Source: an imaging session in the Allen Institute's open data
# Same picture, different cells: small eye movements recast layer 2/3 of mouse visual cortex

Two neurons in the primary visual cortex of this mouse preferred the same photograph, yet they took turns answering it. One fired for several flashes and fell silent, the other took over, and then they swapped back. Nothing on the screen had changed. The eye had moved by a few degrees.

That pair is an extreme case of what much of the population did. Most picture-selective cells kept their favourite picture through an hour of viewing, but only a third kept it across an eye shift of about five degrees. Such a shift also revived adapted responses about as well as a new picture did. And because this mouse held its eye differently when running and when resting, part of what looked like an effect of running was an effect of where it was looking.

## The circuit and the experiment

Excitatory cells in layer 2/3 of primary visual cortex (V1) combine input from layer 4 and the thalamus with local inhibition, feedback and arousal signals, and send the result to higher visual areas. Each responds to a particular pattern on a small patch of retina, its receptive field. A picture fixed on a screen is the same stimulus for such a cell only while the eye stays put.

This Allen Institute session followed 126 excitatory cells, 175 µm deep, in one 114-day-old female mouse. The calcium indicator GCaMP6f reported their activity 31 times a second. The mouse had been trained to lick when a repeatedly flashed picture changed. On this day it only watched, head fixed on a running disc, with no spout and no reward. The eight pictures were still fairly new: it had trained on another set and seen these in just one earlier session.

For an hour, a picture appeared for 250 ms every 750 ms. It changed 354 times, typically after 12 flashes, and 171 flashes were left out. Five minutes of grey screen came before and after, and ten showings of a 30-second film ended the session. Below, a cell "answers" a flash when it produces a detectable calcium event within 450 ms. Single spikes can be missed, so silence means little firing and not necessarily none.

The mouse ran during 68% of flashes, typically at 36 cm/s. It also made about 12 saccades, or rapid eye movements, per minute, with a median horizontal size of about 5.5°. (Angles rest on an assumed camera scale and are approximate.) Fast running held the eye near one position, called central here. At rest the eye often sat aside, meaning more than 3° away in one direction and typically 5°. It was aside for 53% of flashes when the mouse was still and for 3% when it ran fast.

## A few cells answer each flash

Population activity began to rise about 65 ms after a picture appeared and peaked near 160 ms. Over the hour, 92 cells (73%) were driven by at least one picture, and 82 of these clearly distinguished among pictures. Their second-best picture typically drew 31% of the best response.

Any one flash, however, recruited a median of three cells, and ten cells supplied 60% of all flash-evoked activity. The typical selective cell answered only 9% of the flashes of its best picture. Just seven answered more than half. Even so, the population's response to a single flash identified the picture 73% of the time, against 12.5% by chance.

Sparse responses are usual in this layer, and probably reflect narrow input tuning combined with strong inhibition and a high firing threshold. Other mice in this task showed that novel pictures recruit more excitatory cells than familiar ones (Garrett et al., 2020, eLife). This session has no familiar pictures to compare with. What it can show is one reason why a selective cell so often misses its own picture.

## Eye position decides which cells answer

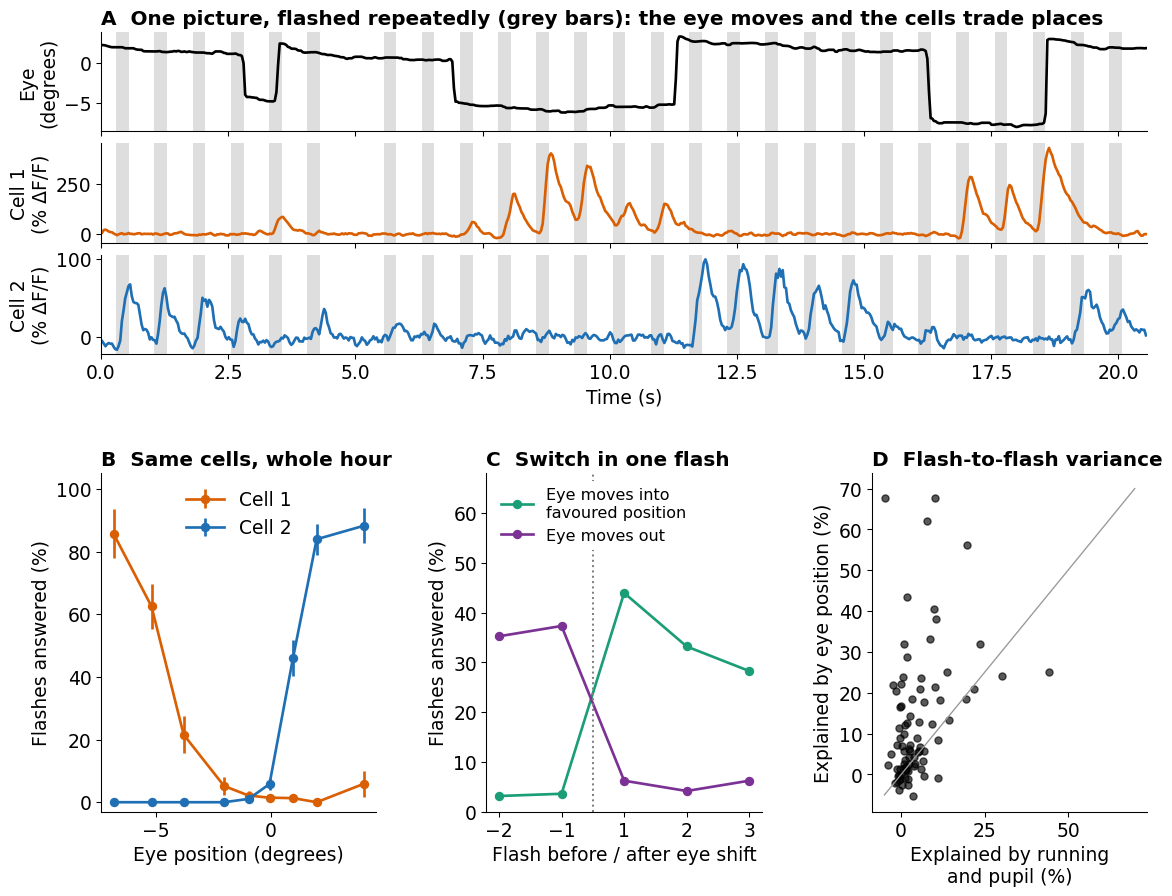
Panels A and B show the two cells of the opening, chosen for their clarity. The first answered 86% of flashes when the eye was far aside and about 1% when it was in the centre. The second went from 6% to 84% over just two degrees in the other direction.

Eye position mattered in 56 of the 82 selective cells, after allowing for running, pupil size, elapsed time, repetition and brain movement. On held-out trials it predicted an average of 13% of the flash-to-flash variance in a cell's response to its best picture: about 6% in the median cell and over 30% in ten cells (panel D). Running and pupil together predicted an average of 5%, and elapsed time under 1%. Among the 33 cells that answered at least a tenth of their best picture's flashes, the typical cell answered 60% at its most favourable eye positions and under 4% at its least favourable.

The switch took one flash (panel C). Across 75 eye shifts during an unchanging picture, eye-sensitive cells whose favoured position the eye had entered went from answering 4% of flashes to 44%. Those whose favoured position it had left dropped from 37% to 6%. The same shift often turned some cells on and others off, which a general surge of arousal would not do. The switch also occurred when running speed held constant, and the dependence on eye position survived a much stronger subtraction of background glow from the surrounding tissue.

The likely mechanism is simple. A saccade slides an edge or a texture into one receptive field and out of another, and the firing threshold turns a modest change of input into a nearly all-or-none change of output. This is far from a full account of variability. All the measured factors together predicted only 18% of the variance, and the most reliable cell of all barely depended on where the eye pointed.

## Preferences survive an hour better than they survive a saccade

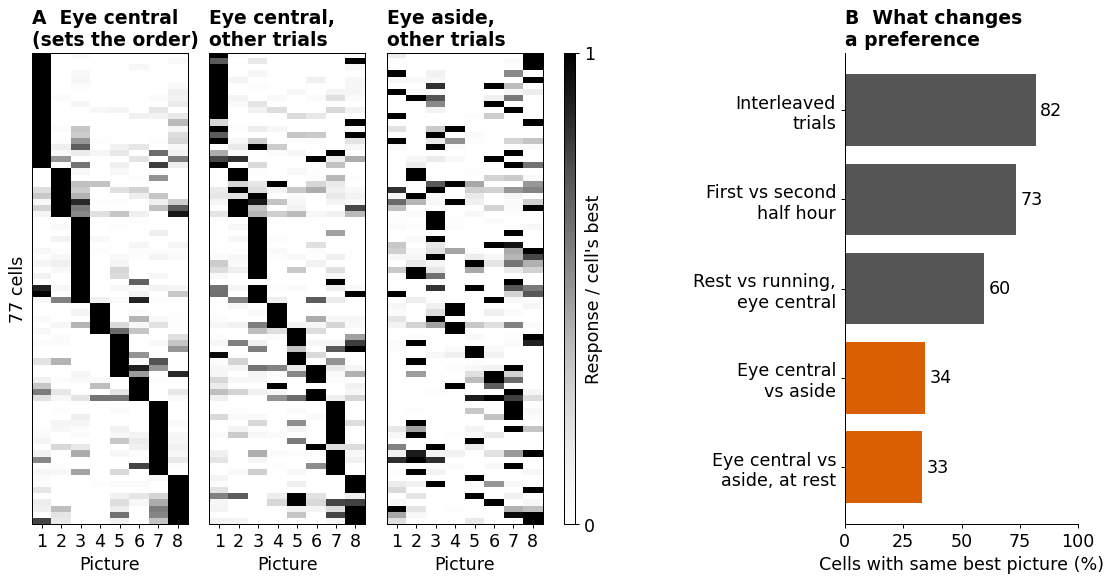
Between interleaved sets of trials, 82% of selective cells kept the same best picture, which shows how repeatable the measurement is. Between the first and second half hour, 73% did. Between central and aside eye positions, only 34% did, where unrelated splits of the same size gave 73–87%. The preferences seen with the eye aside were not noise: they repeated in 79% of cells. Nor were they due to running, since agreement between the two positions was 33% within rest alone. Going from rest to running with the eye central left 60% of preferences intact.

Two mechanisms could make a cell depend on eye position. A signal about the eye's angle could turn the cell's gain up or down, in which case one position should be better for every picture. Or the cell could simply see a different part of each picture, in which case the better position should vary from picture to picture. The cells followed the second rule. In 55 cells that answered two pictures, the bias toward one eye position repeated almost perfectly for the same picture (correlation 0.95) and hardly carried over to the other (about 0.15). In 23 cells it reversed, and in about a dozen of them the reversal was clearly beyond noise. This also argues against the cells moving in and out of focus, which would affect all pictures alike.

The film gave independent support. Population responses to the same half-second of film correlated at 0.42 when the eye was within a degree of the same position on two showings, and at 0.24 when it was 4–8° away.

The population tolerated the shift better than most of its members did. A readout built from central-eye responses identified 72% of pictures with the eye central and still 58% with it aside. Part of even that loss went with resting, for at rest the readout scored just under 60% in either position.

Some slow change also remained. With the eye central throughout, 63% of cells kept their best picture across half hours, against 76% across interleaved trials. The changes lay mostly among weak responders, since 30 of the 33 more reliable cells kept theirs. Behavioural change is known to be able to mimic drift in visual cortex (Sadeh and Clopath, 2022, eLife). Here eye position altered preferences far more than time did, but it did not explain away the effect of time.

## An eye shift revives adapted responses

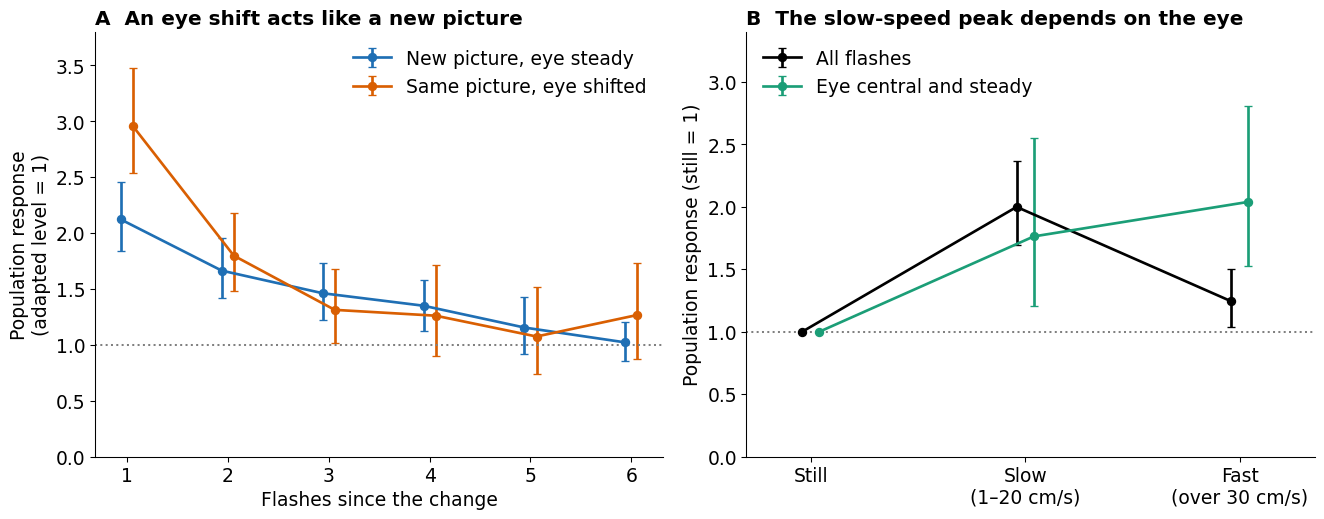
With the eye steady, a new picture evoked 2.1 times the response to a well-repeated one (95% interval 1.8–2.5). The response sank back by the fifth flash, about three seconds later (panel A). This adaptation needed neither licking nor reward.

When the picture stayed the same and the eye shifted by more than 3°, the next flash evoked 3.0 times the adapted response (2.5–3.5), and this too faded within about five flashes. Saccades come with movement and arousal, which inflate that figure. After allowing for speed, pupil, eye position and time, the two boosts were nearly equal: 1.8-fold for a new picture and 1.7-fold for a new eye position. Both together gave only 2.0-fold, as if they drew on the same reserve, though this rests on 30 flashes.

A plausible mechanism is depression of recently used synapses, which has been proposed as the short-term memory that mice use in this task (Hu et al., 2021, PLoS Computational Biology). Synapses tied to retinal locations would be relieved equally by replacing the picture and by moving it on the retina. If so, the size of the response in this layer cannot tell the mouse whether the world changed or its own eye moved.

A non-visual contribution is also possible. V1 receives a saccade signal from the pulvinar nucleus of the thalamus (Miura and Scanziani, 2022, Nature). Saccades on the grey screen did raise activity here, although by only about a quarter as much as the boost to a flash. One prediction of the adaptation account was not clearly met: returning to a just-visited eye position gave only slightly less boost than moving to a fresh one, within the margin of error.

The cells showed no sign of expecting the flashes. None responded reliably to an omission, and the population stayed at its between-flash level. The flash after an omission was not clearly stronger than the one before it. Allowing for picture, repetition and behaviour, the one after was about 30% stronger than other repeats and the one before about 15%. The earlier rise remains unexplained and may be chance, since omissions could not be foreseen.

## Running changes both the view and the circuit

At face value, the population preferred slow movement (panel B above). Its flash response was 2.0 times the resting level at 1–20 cm/s and only 1.2 times above 30 cm/s. Speed tuning that peaks in the middle is known in this cortex (Christensen and Pillow, 2022, Nature Communications). But slow movement in this mouse was a matter of starts and stops, and saccades accompanied 28% of those flashes, against under 6% at rest or at full speed. The resting eye also often sat aside, where these cells together responded twice as strongly, and this hid the gain of fast running. With the eye central and steady, the peak disappeared: 1.8 times rest for slow movement and 2.0 for fast. A slow-speed advantage did remain with the eye aside, where fast running was rare.

Single cells were affected in the same way. Of 58 cells active enough to compare, 23 at least doubled their response in fast running and 19 at least halved it. Sixteen of those 19 favoured the aside position even at rest, so running took away their preferred view. Eleven still looked suppressed at matched eye positions, so the eye is only part of the explanation.

Fast running also quietened the background. During omitted flashes, activity was just 16% of its resting level (interval 8–31%), or 23% without one cell that supplied half the resting activity. In the short gaps between ordinary flashes the drop was much smaller, to 73%, and was seen only in the first half hour. With stronger responses against a quieter background, single flashes identified the picture 78% of the time in fast running and 58% at rest, with the eye central in both cases.

Arousal, as far as the pupil reveals it, did not account for the stronger responses. At matched eye positions, fast running still raised them about 1.6-fold after allowing for pupil size and elapsed time, which points to a signal tied to movement itself. The quieter background suggests added inhibition. Running is known to activate all three main classes of inhibitory neuron during visual stimulation (Pakan et al., 2016, eLife), but none of them was recorded here.

## Activity on a blank screen has a different cast

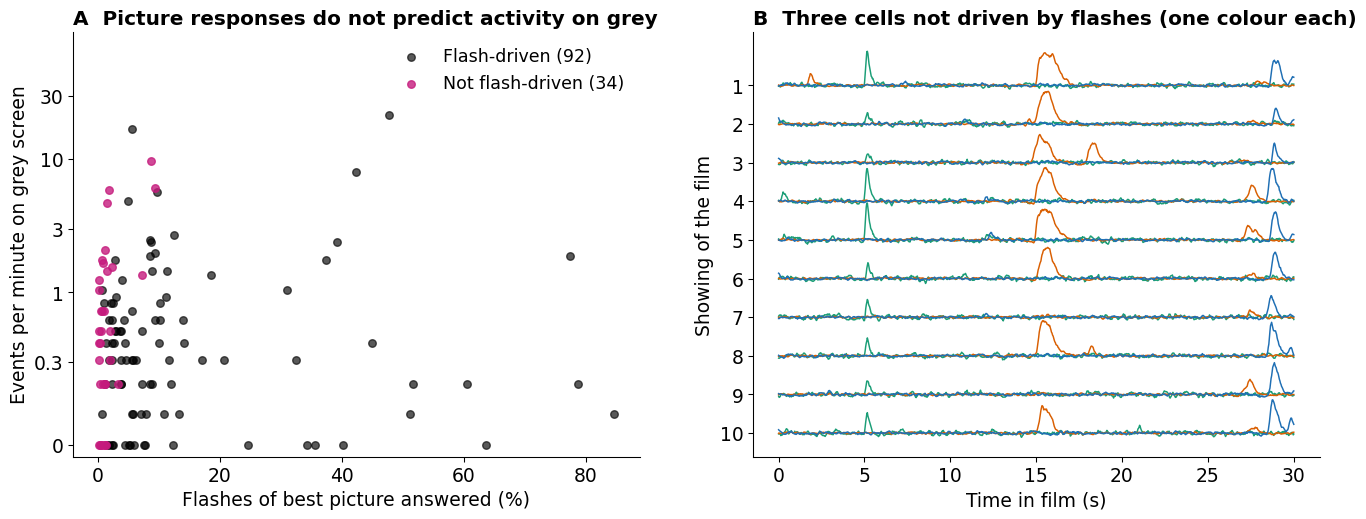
On the grey screen the median cell produced 0.4 events per minute, and 23 cells produced none in nearly ten minutes. How strongly a cell answered its best picture said nothing about its activity on grey (rank correlation 0.01; panel A shows the same for reliability). Nine of the ten strongest picture cells together supplied 49% of flash-evoked activity and 3% of grey-screen activity. The tenth was a striking exception, producing 29% of all grey-screen activity by itself.

Spontaneous activity showed no clear trace of the picture preferences. Among 54 cells active in the final grey period, pairs with similar preferences were no more likely to be active together (correlation 0.01). About ten of the 1,400 or so pairs both fluctuated together from flash to flash and were active together on grey, the strongest being two neighbours whose signals may mix. The other pairs showed almost no such link, although five minutes of such sparse activity could hide a weak one. What did carry over was the cast: the cells active on grey were largely those active during omissions (rank correlation 0.61). Input related to movement and arousal may set this background.

The second grey period was six times as active as the first. The mouse ran through 95% of the first and 45% of the second, but the difference persisted at matched fast speeds. An after-effect of the hour of pictures is one guess. A change from steady running to short bouts is another.

## Many unresponsive cells were waiting for something else

Thirty-four cells were not driven by any of the eight pictures. Nineteen of them (56%) responded at repeatable moments of the film, some on only three or four showings, a share similar to that among the flash-driven cells (46%). One produced five events in the entire hour of flashes, then fired on all ten showings of the film, always within the same quarter of a second (blue in panel B above). Such cells probably need a feature, or a motion, that eight still pictures did not supply.

Three of the 34 were quite active and followed behaviour. They were roughly three to six times as active during slow movement as at rest, and dropped back in fast running.

In all, 15 cells, 12% of the population, produced no reliable events to either pictures or film. They were capable of firing: each produced at least one large transient, a rise in fluorescence of 90% or more. Most also showed a faint fluorescence change locked to the film, which could be weak firing or light from nearby fibres. The true silent share is therefore uncertain, all the more because cells that never light up tend to escape detection.

## What this session adds

These results come from one plane in one mouse, whose eye movements were spontaneous and whose receptive fields were not mapped. They show that a cell's "preferred picture" in layer 2/3 belongs jointly to the cell and to the position of the eye, and that a few degrees are enough to change it. The interpretation is that both selectivity and short-term memory in this layer are tied to the retina. Recognising that a shifted picture is the same picture would then fall to the population as a whole, or to the areas that read it. A testable guess follows: a mouse performing the task should be more likely to report a change falsely just after a saccade, unless a signal about the eye movement cancels the revived response.

